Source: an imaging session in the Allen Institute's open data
# The mouse quit, and the neuron kept working

For about seven minutes a mouse earned water with a single neuron in its motor cortex. When that cell fired a burst during a trial, a motor pulled a water port towards the mouth. Then the mouse stopped drinking, and the neuron carried on. Three times in a row it brought the port within reach, and each time the port sat there for ten seconds without a lick.

This lapse pulls apart two things that normally go together: the activity that earns a reward and the activity of an animal that takes one. The cells that had accompanied drinking lost three quarters of their activity. A small group that had been firing in the gaps between drinks took over. The neuron driving the port was one of the most independent active cells in the field, and it burst at least as often when the mouse ignored the task as when the mouse worked.

## The circuit and the task

The cells are excitatory neurons 150 µm deep in primary motor cortex, in upper layer 2/3. Neurons of this layer combine input from sensory cortex, thalamus and each other, and they drive the deeper cells that carry motor commands out of the cortex. In this head-fixed, five-month-old male they made the calcium indicator GCaMP6s, which brightens after spikes. Two-photon imaging followed 464 of them in a field about 0.7 mm wide, for 66 seconds of rest and, several minutes later, for nine minutes of task.

One cell, the conditioned neuron, controlled the port. Each of 57 trials opened with the port withdrawing and a tone. For up to ten seconds the port stepped closer whenever the cell's brightness passed a threshold, and faster the brighter it became. Nine steps completed the journey, and a lick then released water. The port arrived on 51 trials and the mouse collected 47 rewards. The link from brightness to speed was weakened around trials 20 and 53.

In published work on this task, mice get a new conditioned neuron each day. Its activity rises about 2.2-fold on average within 40 trials, while most other cells change little (Daie and colleagues, bioRxiv 2026, PMC12991118). How many earlier sessions this mouse had is unknown.

Below, an "event" is an abrupt calcium rise well above a cell's noise, probably several spikes. A "burst" is a rise in the conditioned neuron of at least half its resting brightness. "Active cells" are the 117 with at least two events a minute while the mouse worked, in trials 1 to 51.

## 1. When the mouse stopped, activity changed hands

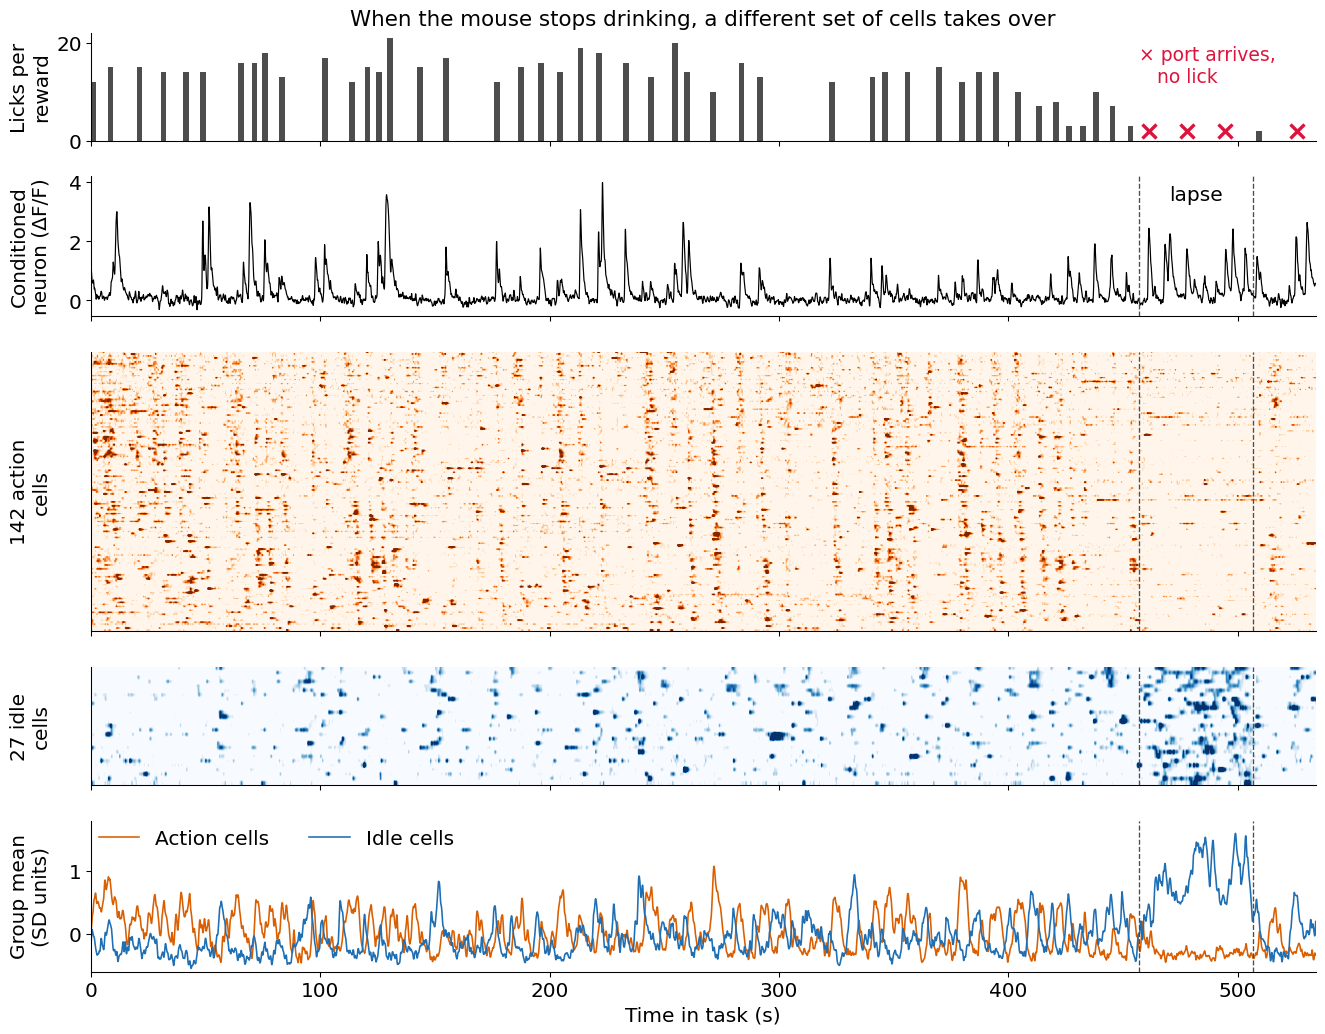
For 44 trials the mouse took a typical 14 licks per reward. Over the next seven it took between 3 and 10. Then came the lapse, 50 seconds spanning trials 52 to 54 without one lick. The mouse collected only one more reward, with two licks.

The circuit as a whole became only a little quieter, going from 1.9 to 1.5 events per cell per minute. What changed was which cells fired. Call the 142 cells that normally peaked between one second before and three seconds after water the action cells. They fell from 2.3 to 0.5 events a minute. The lowest of nine earlier stretches of the same length was the last, at 1.7, as licking faded. Of all active cells, 32% had no event during the lapse, against typically under 10% in those earlier stretches.

Meanwhile 27 cells, here called idle cells, more than doubled their rate and exceeded five events a minute. They went from 3.5 to 10.5 on average. They make up 6% of the population, and their share of all events rose from 11% to 40%. Picking cells for their increase inflates these figures, but cells picked on one half of the lapse still doubled their rate in the other half. The same rule picked about ten cells in a typical earlier stretch, and 21 in the opening one.

The action cells had not slipped out of focus. Their resting brightness changed by about 1%, and early in trial 56 they briefly returned to their working rate. Nor does a failed lick sensor fit well, since licking faded gradually and the cortex changed with it.

The likely cause is a change in the whole animal, perhaps satiety or drowsiness, that removed the movement-related drive to one set of cells and released another. Mice in other tasks drift into disengaged states that go with unusually low or high arousal (Cell Reports 2024, PMC11016285). No pupil or body measurements were available here, so the nature of the state is a guess.

## 2. The port could arrive unheeded, and even without a burst

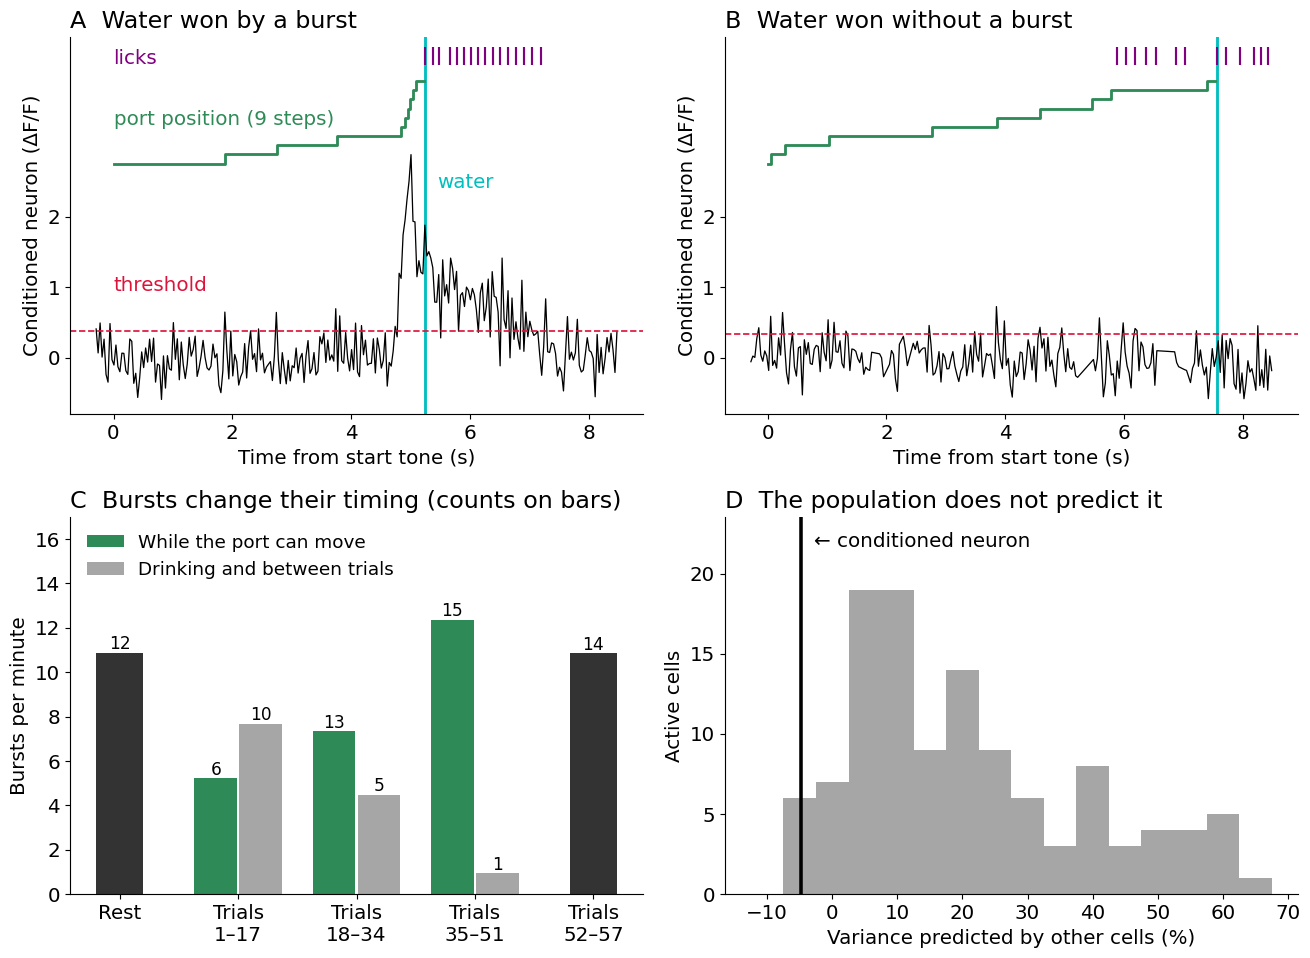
The conditioned neuron burst 10.9 times a minute at rest, 6.6 times a minute while the mouse worked, and 10.9 times a minute over the last six trials. The counts are small (12, 50 and 14 bursts), but they give no sign that working for water made the cell fire more. During the lapse it delivered the port in 4.4 to 4.9 seconds, an ordinary time for this session.

A burst was an effective command (panel A). The port moved at about eight steps a second just after a burst began, against one step a second while the cell was quiet. On the 23 rewarded trials that ended with a burst, water followed its onset by about half a second.

Yet that slow background creep supplied 46% of the steps that moved the port. The threshold lay so close to the cell's resting brightness that about one image in ten crossed it while the cell was quiet. Of the 45 fully recorded rewards before the lapse, 10 came with no detectable burst (panel B), or 7 to 15 with looser or stricter definitions. These trials took a median of 6.3 seconds, against 3.7 with a burst. Five of them fell within the first ten trials, when the mouse's score was perfect.

The creep probably came from photon noise riding on a slightly raised baseline. The cell was about 7% brighter on these trials than on trials when the port failed to arrive. The surrounding mesh of axons and dendrites, the neuropil, was brighter too, so stray light or isolated spikes could have tipped the balance. Either way, a high success rate here is weak evidence of control.

## 3. The neuron's bursts became better timed, but smaller

By the usual measures this neuron did not learn. It produced 6.5, 6.2 and 7.0 bursts a minute across the three thirds of the working period. Its brightness in the second before reward showed no trend, and trials did not get shorter, although the weakened link to the port may have hidden a small gain. Its bursts actually shrank, from a median peak of 180% above resting brightness in the first third to 100% in the last, and its average activity halved. The focus probably shifted slightly about four minutes in, but bursts regained their size once the mouse quit, which argues against a purely optical cause.

Its timing changed too (panel C). Bursts are useful only between the tone and the port's arrival, a window that filled about half the time both early and late. In trials 1 to 17, only 6 of 16 bursts fell inside it. In trials 18 to 34 it was 13 of 18, and in trials 35 to 51 it was 15 of 16. The useful rate rose from 5.2 to 12.4 bursts a minute, and the wasted rate fell from 7.7 to 0.9. Most wasted bursts had come within four seconds after water, and about three quarters closely followed another burst.

The shift is unlikely to be chance (p = 0.001, and 0.02 or less with other burst definitions), though it was noticed after the fact and needs repeating. None of the other 92 cells with enough events shifted as far in this direction.

This could be learning. A burst after water earns nothing and delays the next trial, which waits for the cell to fall quiet. The circuit may have learned to hold the cell down during drinking and release it during the wait. But the fall in wasted bursts (p = 0.005) is firmer than the rise in useful ones (p = 0.06), and the final useful rate barely exceeds the resting rate. A cell that simply became less excitable, with smaller bursts and fewer repeats, might produce much of the same pattern, as might a mouse that grew calmer as it drank.

## 4. The neuron fired largely alone

Most active cells had partners. The rest of the population predicted about 15% of a typical active cell's moment-to-moment variance in fresh stretches of the recording, and half or more for the most strongly coupled cells. For the conditioned neuron it predicted nothing (panel D), placing it in the least predictable tenth of active cells. Its best partner correlated with it at 0.16, against 0.33 for the best partner of a typical active cell.

No group of cells reliably announced its bursts either. Some cells were active before them, but no more than at the same delay after the tone on trials when no burst came (23 bursts, p = 0.6).

One imaged sheet holds only a tiny share of a cell's inputs, so its drive could still be local. Pooling many sessions, Daie and colleagues found that learning in this task alters local connections, particularly those of cells active before the trial starts. One guess is that a cell so weakly tied to its neighbours gives that mechanism little to work with.

## 5. The wider circuit followed the mouse's actions

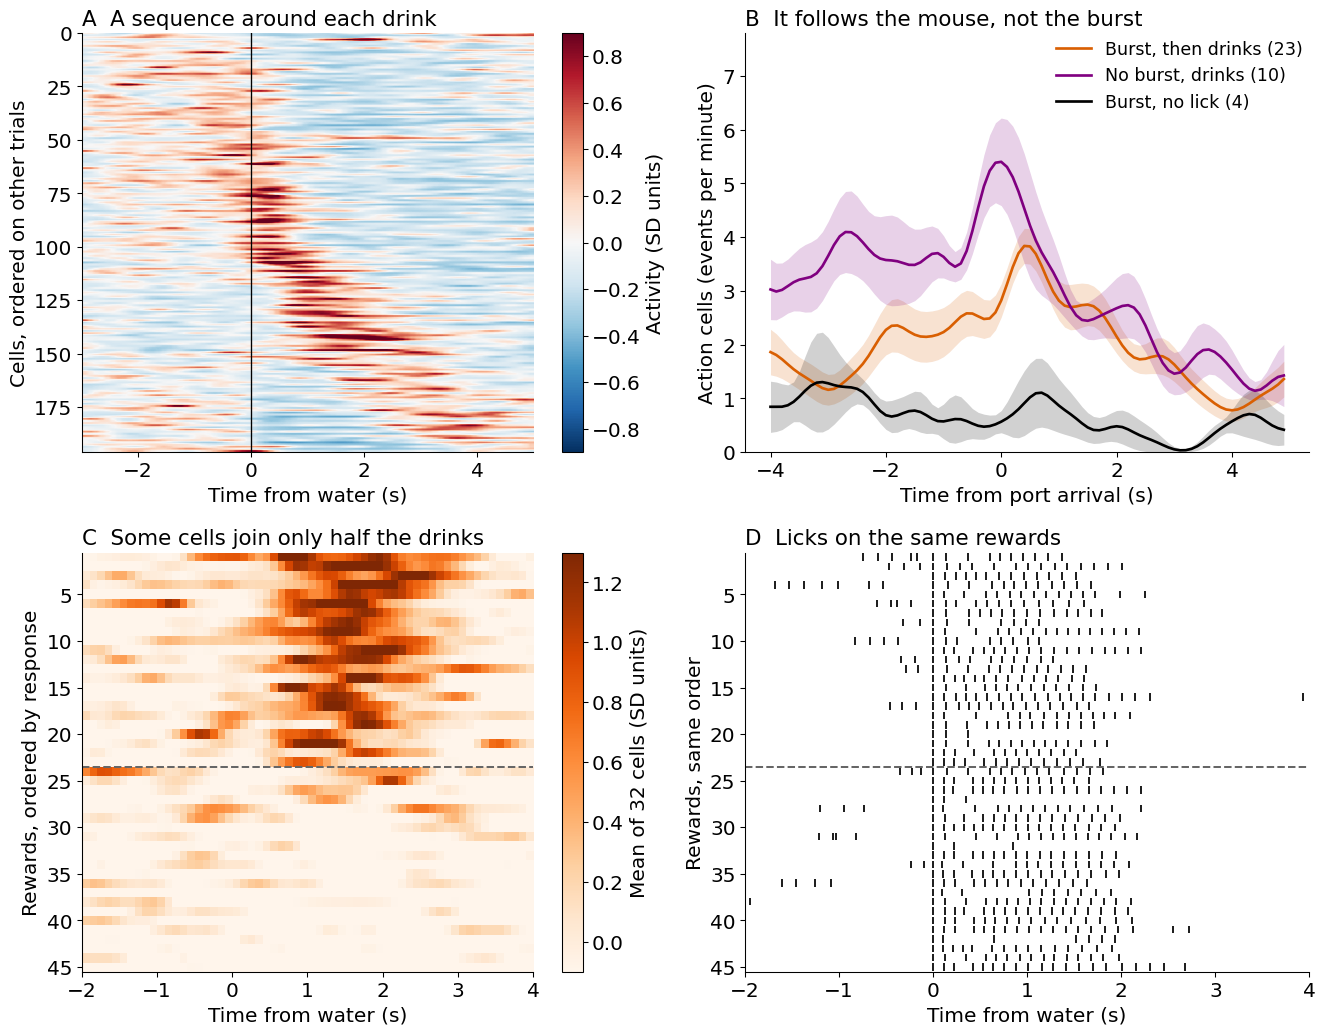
While the mouse worked, 196 of the 464 cells (42%) changed their activity reliably around reward. They formed a loose sequence (panel A). Fifty-nine peaked before water, 53 in the first second of licking, 51 over the next two seconds as the bout ran out, and 33 later still. A cell's peak time typically agreed to about half a second between alternate trials. Removing the neuropil signal more aggressively still left 174 such cells.

The tone had less effect. Sixteen cells changed abruptly at the start of the trial, where chance would give about five, and few if any were individually secure. The conditioned neuron showed no response to it.

The session's accidents show what the sequence depends on (panel B). When the port crept in without a burst, the action cells fired at least as strongly as usual. The mouse touched the approaching port early on 9 of those 10 trials, but rarely when a burst rushed it in, and the cells of the first licking second started early too. When a burst delivered the port and the mouse ignored it, the action cells averaged 0.6 events a minute around arrival, against 3.1 when it drank. There were only four such trials, all after the mouse had disengaged, but all four ranked below nearly every rewarded one.

So the burst was not needed for the sequence, and burst and moving port together were not enough to start it. The sequence most likely reflects the preparation, execution and sensory feedback of the mouse's own movements, or the arousal that comes with them.

## 6. Similar drinks came with two different cortical patterns

The later part of the sequence tended to be either strong or absent, with a few drinks in between (panels C and D). On 23 of the 45 rewards, a group of 32 cells switched on about half a second after water and averaged 6.7 events a minute. On the other 22 rewards they managed 1.4. Five cells did the reverse, with 1.7 and 9.6 events a minute. Separate halves of the late-firing cells ranked the rewards in much the same way (correlation 0.85).

The two patterns swapped 17 times with no trend across the session, so they are not slow drift. The mouse drank in both, with 13 against 15 licks at about 7.5 a second, so the larger group does not simply signal water or count licks. The drinks did differ in detail. When that group fired, the first lick came sooner (0.10 against 0.15 seconds after arrival), the opening rhythm was about 6% slower and the bout ended 0.3 seconds earlier. The neuropil signal also rose about twice as much.

My guess is that the mouse had two ways of drinking, for example with and without a shift of the forelimbs or trunk. An average over rewards would label these cells as reward cells and hide the fact that the group sits out about half the drinks.

## 7. The two sides of the lapse were opposed long before it

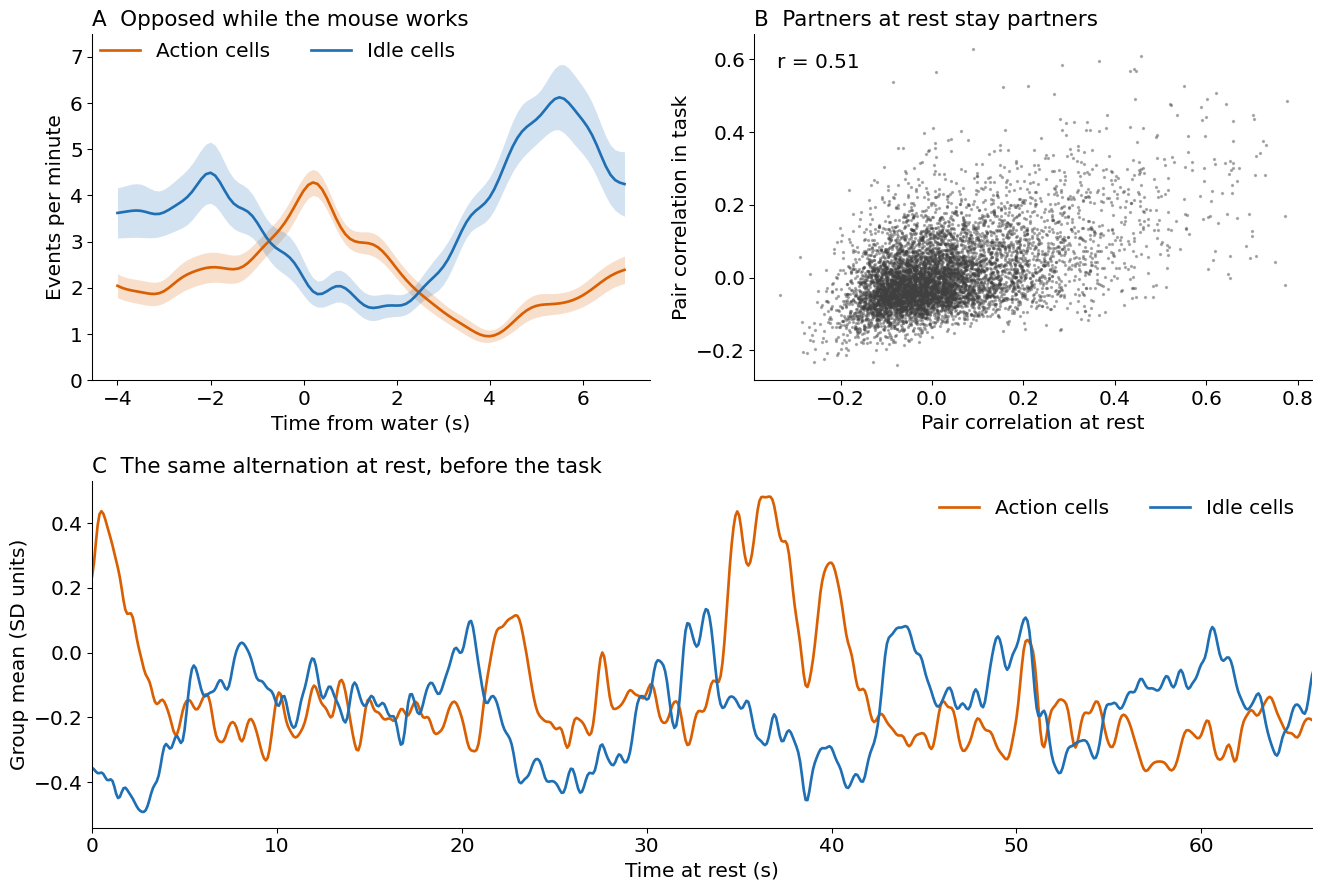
The idle cells were identified by their firing in the lapse, but they followed the task well before it. They produced 4.4 events a minute while the mouse waited for the port and dropped to 1.8 in the three seconds after water (panel A). They rebounded about five seconds after water, typically a second into the next trial. Over the working period the idle and action groups moved in opposition, with a correlation of −0.47. Events detected without any neuropil correction gave −0.46. The idle cells also gained ground before the mouse quit: 21 of the 27 fired more in the last third of the working period than in the first, although the group's rise had levelled off by the middle third.

The opposition appeared at rest too, at −0.39 (panel C), though that estimate comes from one minute of recording and falls to about −0.2 without neuropil correction. Pairs of active cells that fired together at rest tended to do so in the task (panel B). The two patterns of pairwise correlation agreed at 0.51, close to the 0.51 to 0.66 by which one minute of task resembled the remainder. Much of this agreement came from two spontaneous surges of the action cells, lasting 12 seconds in all. Without them it fell to 0.21.

The task thus seems to have recruited groups that existed before that day's first trial, and that probably fire whenever the mouse stirs or settles. The lapse was still more than a return to rest, because idle cells fired only 3.5 events a minute at rest, a third of their rate in the lapse.

Suppression during movement has a precedent. In whisker motor cortex, about half of layer 2/3 neurons reduce their firing as whisking begins (Neuron 2016, PMC5196025). Local inhibition recruited by the action cells could produce the see-saw seen here. Inhibitory cells were not labelled, and opposing inputs from elsewhere would look the same.

## 8. One patch grew more active while the rest of the field quietened

Cell positions were not available, but close neighbours can be recognised because they share the same surrounding neuropil. About 2% of pairs did, which would correspond to separations under roughly 60 µm. Neighbours were only slightly more alike than distant cells, with mean correlations of 0.022 against 0.009. Action cells showed no clustering at this scale, and 25 of the 27 idle cells had one as a neighbour.

Idle cells did cluster, with 24 neighbouring pairs against about 9 for equally active cells (p = 0.004), and most of those pairs lay in one place. During the lapse the neuropil brightened by 10% around a connected patch of 46 cells, while it dimmed by 7% elsewhere. Cells in the patch rose from 3.1 to 4.8 events a minute, and those outside fell from 1.9 to 1.2. This tenth of the population included a third of the idle cells and the conditioned neuron itself. Action cells were about half as common there as elsewhere.

The patch stood out before the lapse, too. Its neuropil dimmed during drinks, and 39 of its 46 cells could be picked out from that dip alone. The handover was therefore partly regional, although most idle cells lay scattered among action cells outside the patch. My guess is that the patch receives different input, or serves a part of the body that keeps still during drinking.

## What this session adds

This is one field in one mouse, with a single lapse of under a minute. Within those limits it shows a piece of motor cortex whose most visible activity tracked what the animal was doing, while the cell that earned the water ran almost independently from moment to moment. That cell's bursts became better timed and smaller without becoming more frequent, and they continued when the mouse no longer took the reward. An interface reading only this neuron would have reported a willing subject to the end. The surrounding cells showed that the mouse had stopped.

